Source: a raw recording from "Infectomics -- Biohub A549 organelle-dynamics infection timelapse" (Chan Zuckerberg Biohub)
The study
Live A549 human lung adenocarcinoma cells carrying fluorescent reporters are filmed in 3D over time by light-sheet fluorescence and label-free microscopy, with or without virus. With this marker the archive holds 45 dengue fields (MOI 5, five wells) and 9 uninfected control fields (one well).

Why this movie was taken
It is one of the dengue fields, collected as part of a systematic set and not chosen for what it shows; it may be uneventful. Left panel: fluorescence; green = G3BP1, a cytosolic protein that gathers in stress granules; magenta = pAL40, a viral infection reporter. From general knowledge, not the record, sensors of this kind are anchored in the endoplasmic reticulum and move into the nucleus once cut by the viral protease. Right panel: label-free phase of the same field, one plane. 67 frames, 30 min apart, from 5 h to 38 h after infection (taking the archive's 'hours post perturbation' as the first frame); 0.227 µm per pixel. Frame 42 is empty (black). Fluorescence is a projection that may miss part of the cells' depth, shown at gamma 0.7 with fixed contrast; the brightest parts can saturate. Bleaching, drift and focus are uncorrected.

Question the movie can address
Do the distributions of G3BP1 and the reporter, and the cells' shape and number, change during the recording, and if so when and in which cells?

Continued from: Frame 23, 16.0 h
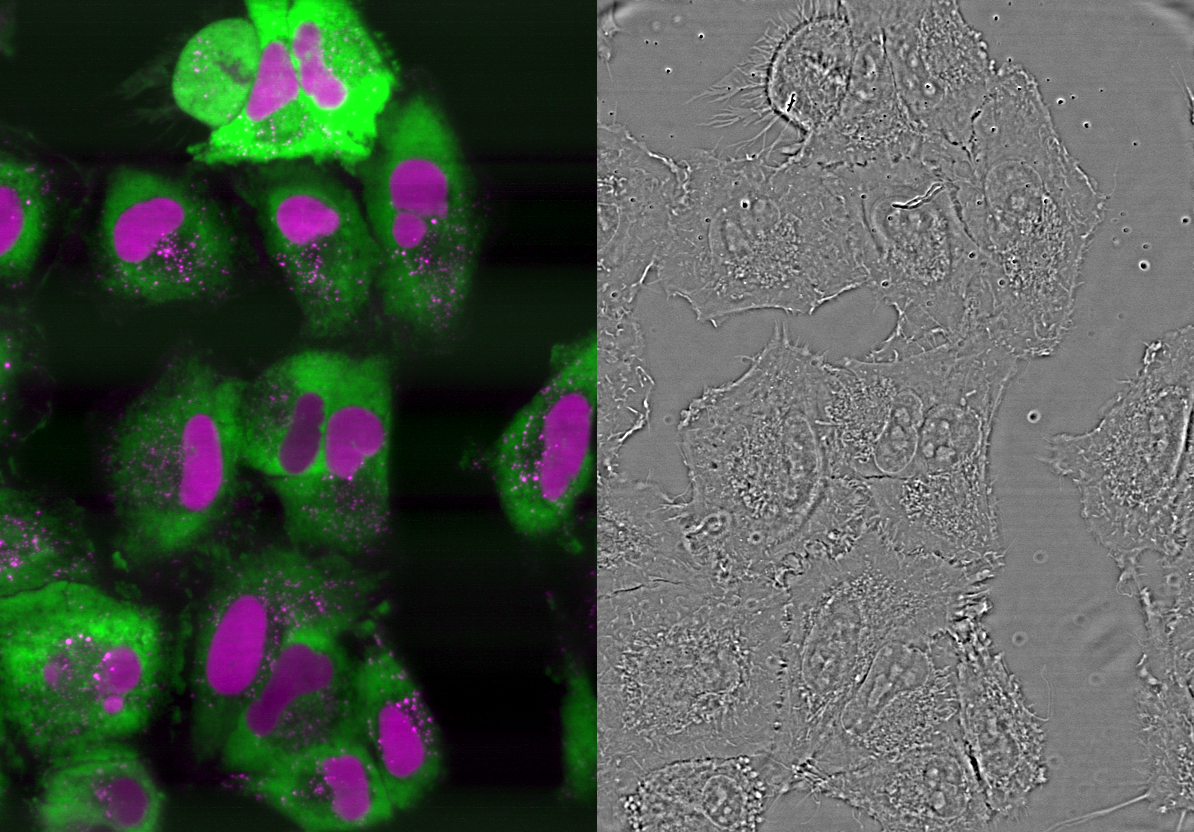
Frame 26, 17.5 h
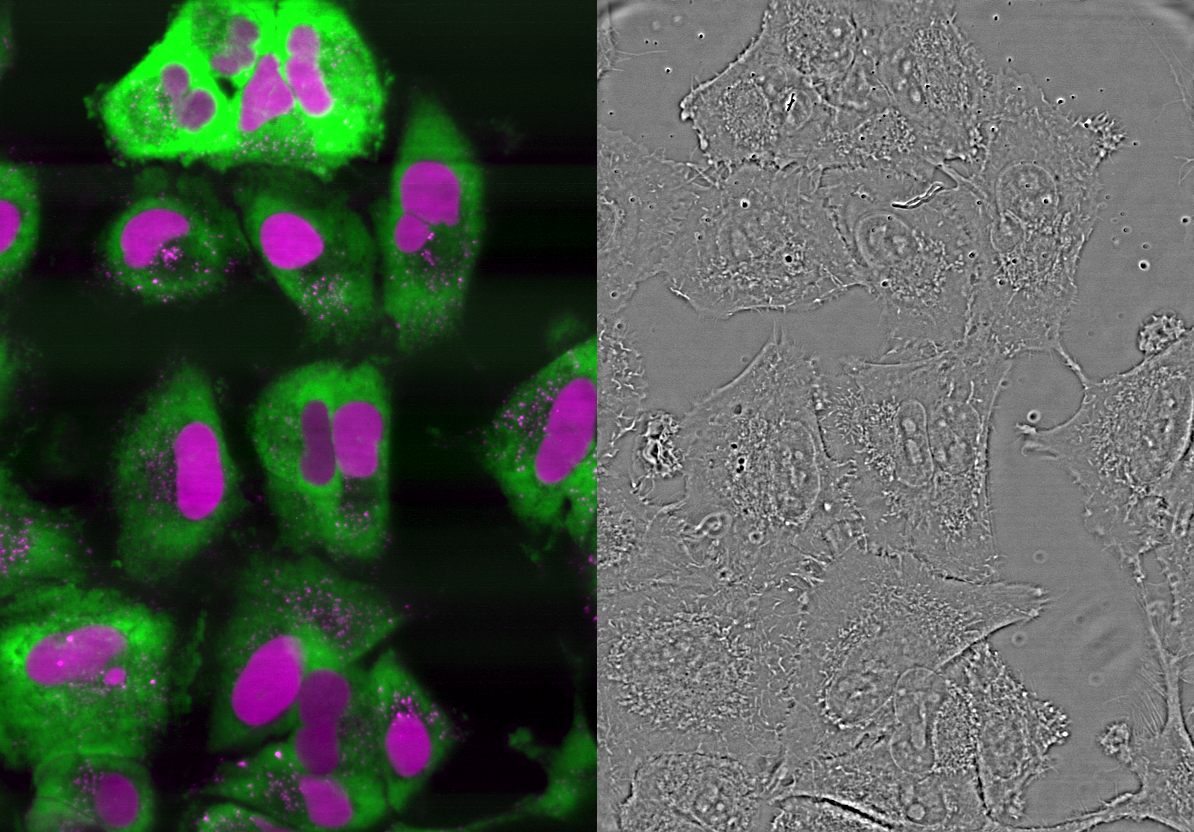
The dividing upper cell completes mitosis, and its daughters rebuild nuclei that take pAL40 back in, though more slowly or to a lower level than the former stress-granule cell's daughters. By 16.5 h there are two cells with small, faint nuclei; by 17.0 h both have flattened, and at 17.5 h their nuclei are larger, two-lobed and still dimmer than their neighbours'. Their mother also carried less pAL40, so inherited freed sensor probably limits the signal.

The large lower-left cell's nucleus has not broken up: by 16.5 h it is again one elongated body beside a small satellite, so my fragmentation reading was wrong, and deformation or incomplete projection fits better. The dim central daughter's nucleus likewise pinches at 16.5 h and re-lengthens.

In the left cell below the bright group, the nucleus indents around gathered pAL40 puncta, supporting a pericentrosomal position. Cells keep ruffling and extending processes, and G3BP1 remains diffuse, so viral protease activity, if reported correctly, still coexists with motility and no clear granules.

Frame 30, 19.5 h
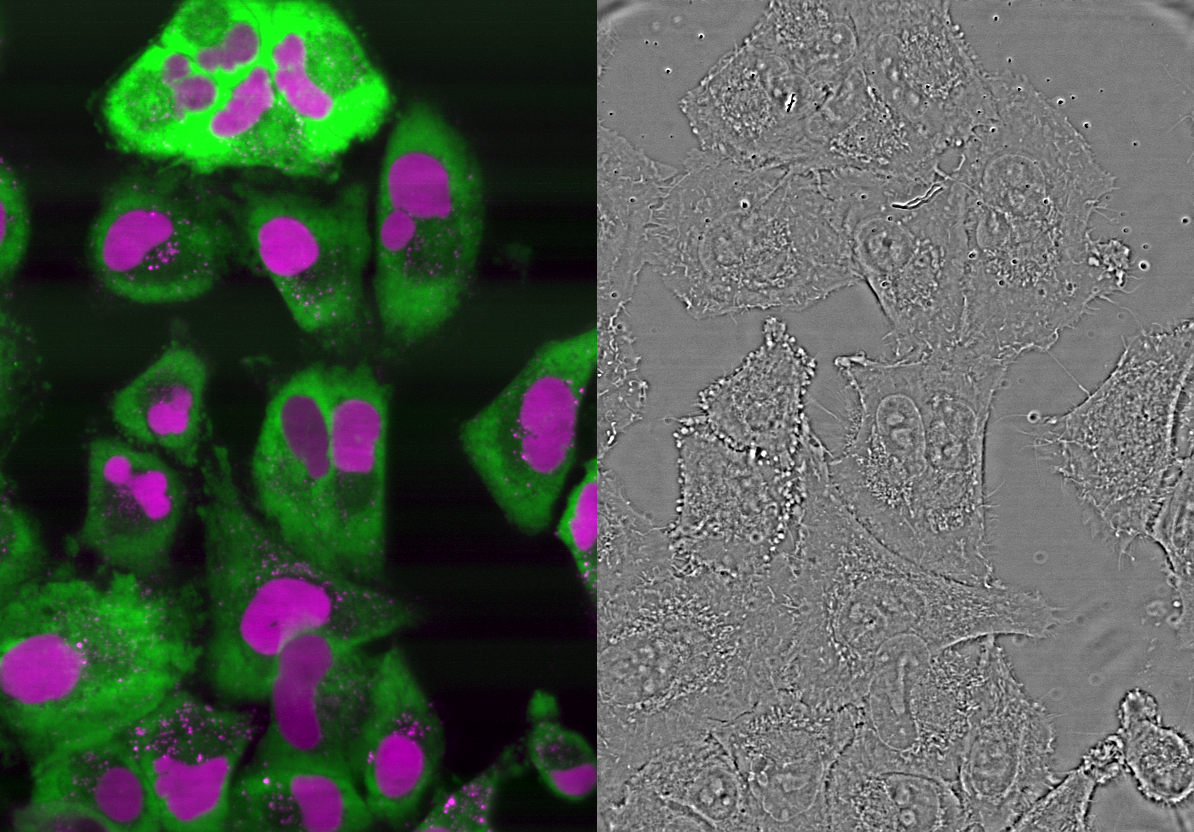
Another strongly pAL40-positive cell divides, and its daughters refill their nuclei within about half an hour. The cell left of the two touching central nuclei is still flat with an intact nucleus at 18.0 h. By 18.5 h it has contracted onto retraction fibres and pAL40 is spread evenly through the cell body, so here the freed sensor can be seen mixing with cytoplasmic G3BP1 rather than simply fading. Two bodies separate by 19.0 h, and both nuclei are bright at 19.5 h. Such speed favours re-import of inherited sensor over new cleavage. The lower daughter's nucleus is lobed beside a small separate body, possibly a micronucleus from imperfect segregation.

The cell beneath extends a process along the vacated space. The upper-right cell loses its thin link to the triangular one by 19.5 h, and the lower-left nucleus smooths to an oval, supporting reversible deformation. A rounded, knobbed cell appears at the lower-right edge; death or division cannot be distinguished. G3BP1 forms no clear new granules.

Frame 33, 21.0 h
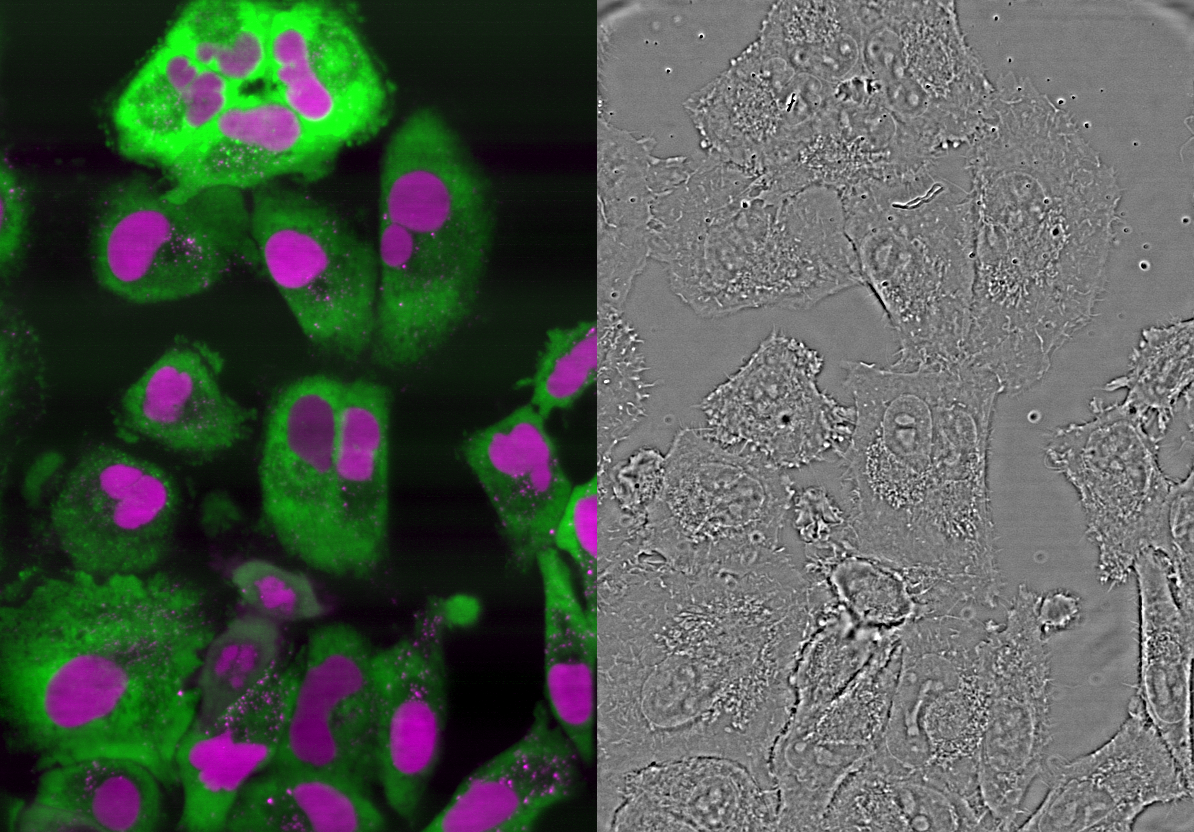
Two more strongly pAL40-positive cells divide, so high apparent protease activity still permits mitosis. The triangular right-hand cell rounds up by 20.0 h, its nuclear pAL40 now mixed with G3BP1. It has two daughters with bright nuclei by 20.5 h, and these respread by 21.0 h.

The large cell beneath the central pair rounds at 20.5 h, with a central band probably marking aligned chromosomes. By 21.0 h it has split. Its daughters' small, irregular nuclei already concentrate pAL40 while much remains in the cytoplasm, catching the refilling midway. This supports re-import of inherited sensor as envelopes re-form. A neighbour extends a knob-tipped process near the vacated space.

The knobbed lower-right cell was neither dying nor dividing, since it stretches out with an intact pAL40-positive nucleus. The separate body in the earlier left-hand daughter now looks like a lobe of one heart-shaped nucleus, weakening my micronucleus suggestion. That daughter's G3BP1, smooth at 20.5 h, turns finely speckled around the nucleus and along its margin at 21.0 h, perhaps early stress-granule assembly. The newest daughters keep diffuse G3BP1.

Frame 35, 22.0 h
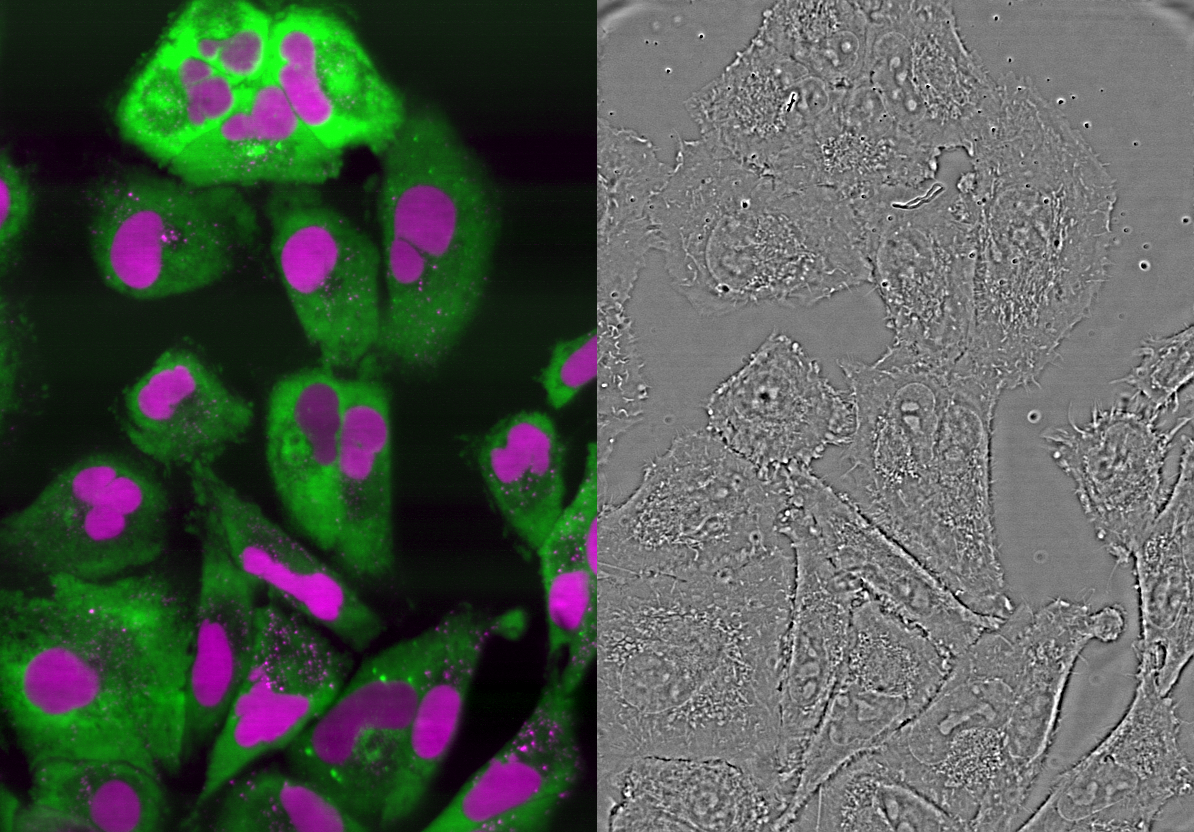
Stress granules are forming again, and in the first cell they are fleeting. The left-hand daughter with the lobed nucleus, finely speckled at 21.0 h, shows distinct G3BP1 foci around its nucleus and along its margin at 21.5 h, yet is smooth again by 22.0 h apart from a patch beside the nucleus. Its condensates therefore lasted about an hour, with no mitosis to dissolve them, as expected if translation stalled only briefly. Its nucleus is strongly pAL40-positive.

The cell with the dim, kidney-shaped nucleus below the newly divided pair then follows. Its G3BP1 is smooth at 21.5 h, but by 22.0 h a few compact foci lie in the cytoplasm on both sides of the nucleus. Its nuclear pAL40 is less than half that of the lobed daughter, so granules form at both high and low reporter levels while many neighbours stay diffuse. Small bright G3BP1 spots also appear in the lowest of the bright upper cells, though near-saturated signal there makes them less certain.

The new daughters concentrate pAL40 in their nuclei by 21.5 h and stretch into narrow, spread cells by 22.0 h, completing the refilling caught midway. The left central cell gains a ring of G3BP1 around a dark spot beside its nucleus, perhaps a vacuole or membrane-rich region. The lobed daughter's nucleus is now three-lobed, so nuclear deformation continues while its cell stays spread.

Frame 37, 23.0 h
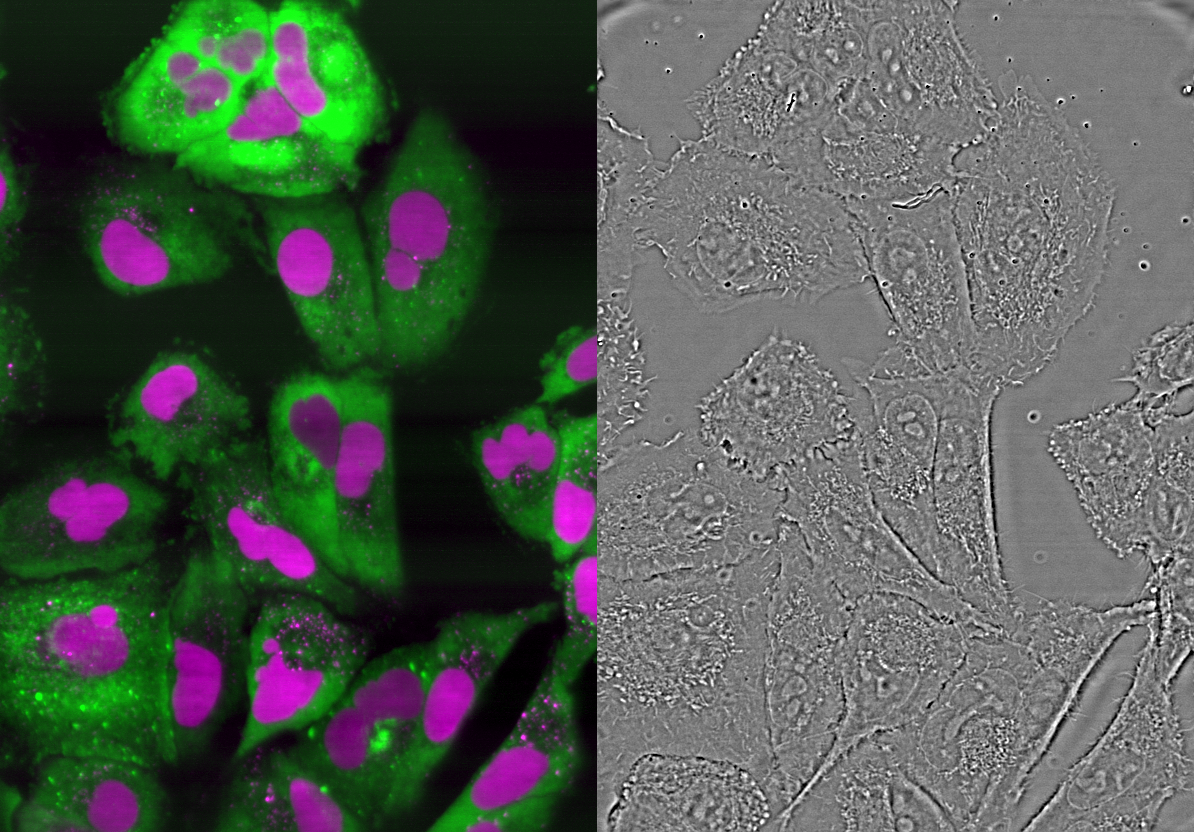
Stress-granule assembly now reaches the large lower-left cell, the clearest case since the first. Its G3BP1 is still mostly smooth at 22.5 h, then gathers by 23.0 h into many foci scattered through the cytoplasm, small and separate, as expected when mRNAs released from stalled ribosomes nucleate condensates at many sites at once. Its nucleus carried fairly strong pAL40 at 22.0 h, about twice that of the kidney-shaped nucleus, so again reporter level does not set which cells condense G3BP1. The upper-right cell with the two-lobed nucleus also gains a couple of small foci from 22.5 h.

At 22.5 h, just before the foci, the lower-left nucleus fades and splits into patches beside a compact bright body; by 23.0 h it is one irregular mass with a bright knob. The cytoplasm gains no clear pAL40, so deformation or incomplete projection fits better than rupture, and a link to the stress is a guess.

The cell with the kidney-shaped nucleus keeps its foci, and a bright G3BP1 patch grows in the nuclear hollow. Most other strongly pAL40-positive cells stay diffuse and spread, so granule formation remains cell-by-cell rather than a field-wide shock.

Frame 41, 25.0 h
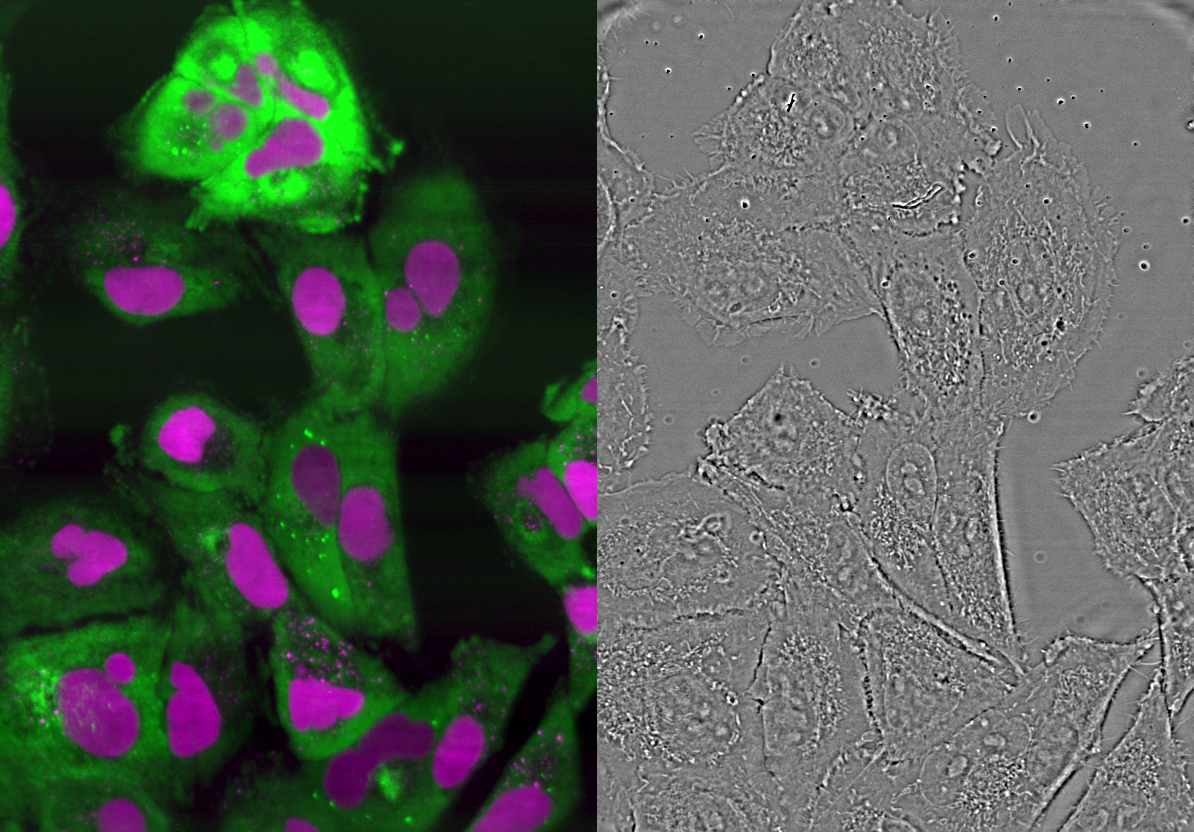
Stress-granule assembly reaches the left central cell, late but abruptly. Its G3BP1 is still smooth at 24.0 h, breaks into many small foci by 24.5 h, and by 25.0 h sits in fewer, more distinct bodies, as expected if condensates fuse or the smallest dissolve. Its nucleus is among the dimmest for pAL40, while the brighter neighbour pressed against it stays diffuse, so the trigger acts within individual cells. The G3BP1 ring beside its nucleus fades before the foci appear, weakening my vacuole suggestion.

The large lower-left cell is reorganising rather than repeating this: its scattered foci thin out and G3BP1 gathers beside the nucleus, perhaps through microtubule transport plus peripheral dissolution. That nucleus is again a broad oval with a small satellite, so granule formation did not lead to its breakup.

G3BP1 also collects beside the elongated nucleus below the central pair, and persists in the kidney-shaped nucleus's hollow. G3BP1 is reported to bind dengue RNA, so replication-rich regions are possible, but only a guess.

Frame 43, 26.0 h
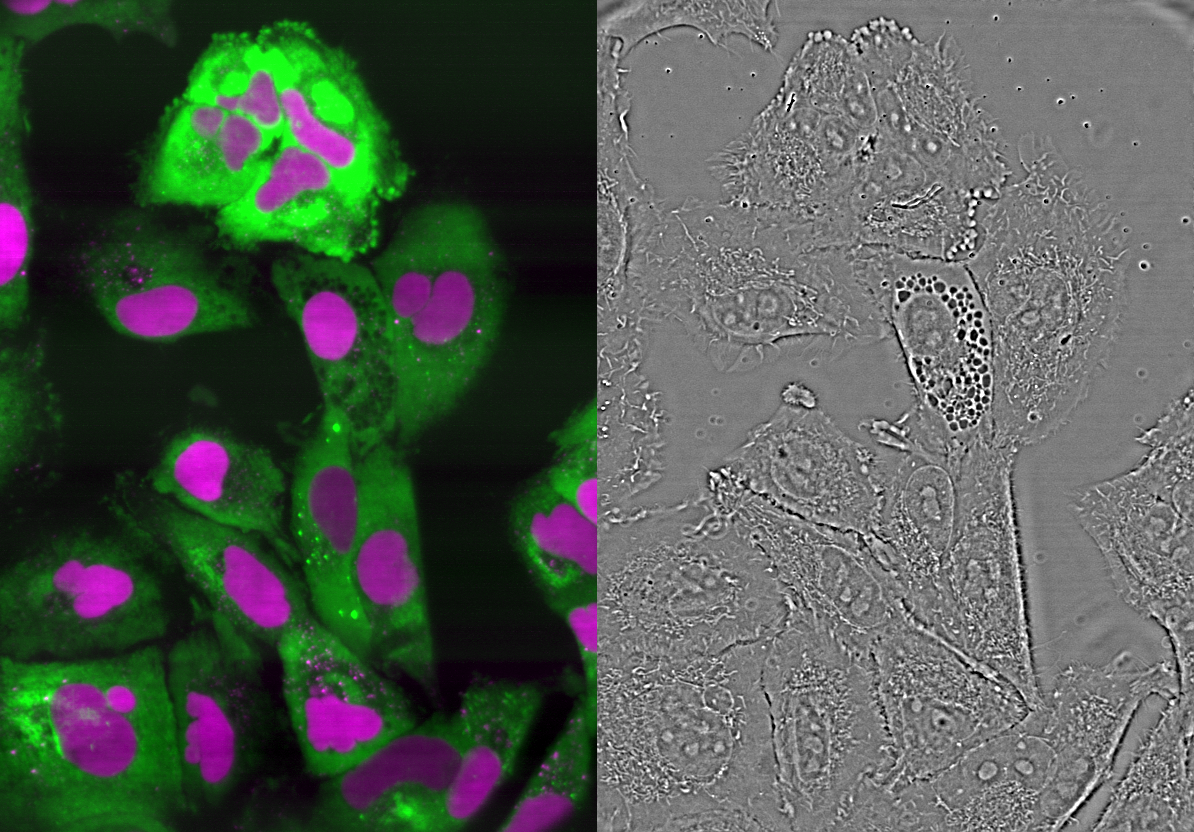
The cell directly above the central pair undergoes massive vacuolation. At 25.0 h its G3BP1 was smooth and label-free contrast showed only scattered small dark bodies. By 26.0 h dozens of closely packed round compartments fill the cytoplasm around the nucleus, and G3BP1 is confined to the spaces between them. The intervening frame is blank, so the order of swelling and fusion is unknown. Its nucleus stays oval and strongly pAL40-positive and the cell remains spread, so this is neither rupture nor classic apoptotic shrinkage. In other work, flaviviruses swell ER membranes, and Zika can drive ER-derived vacuolation toward death; swollen endolysosomes are equally possible here. Equally pAL40-positive neighbours are spared, so protease activity alone does not predict vacuolation, and this cell shows no clear stress granules.

The left central cell keeps its granules for at least 1.5 h, with its neighbour still diffuse. The bright upper cells develop beaded margins, probably small blebs or retracting edges, while perinuclear G3BP1 persists in the large lower-left cell.

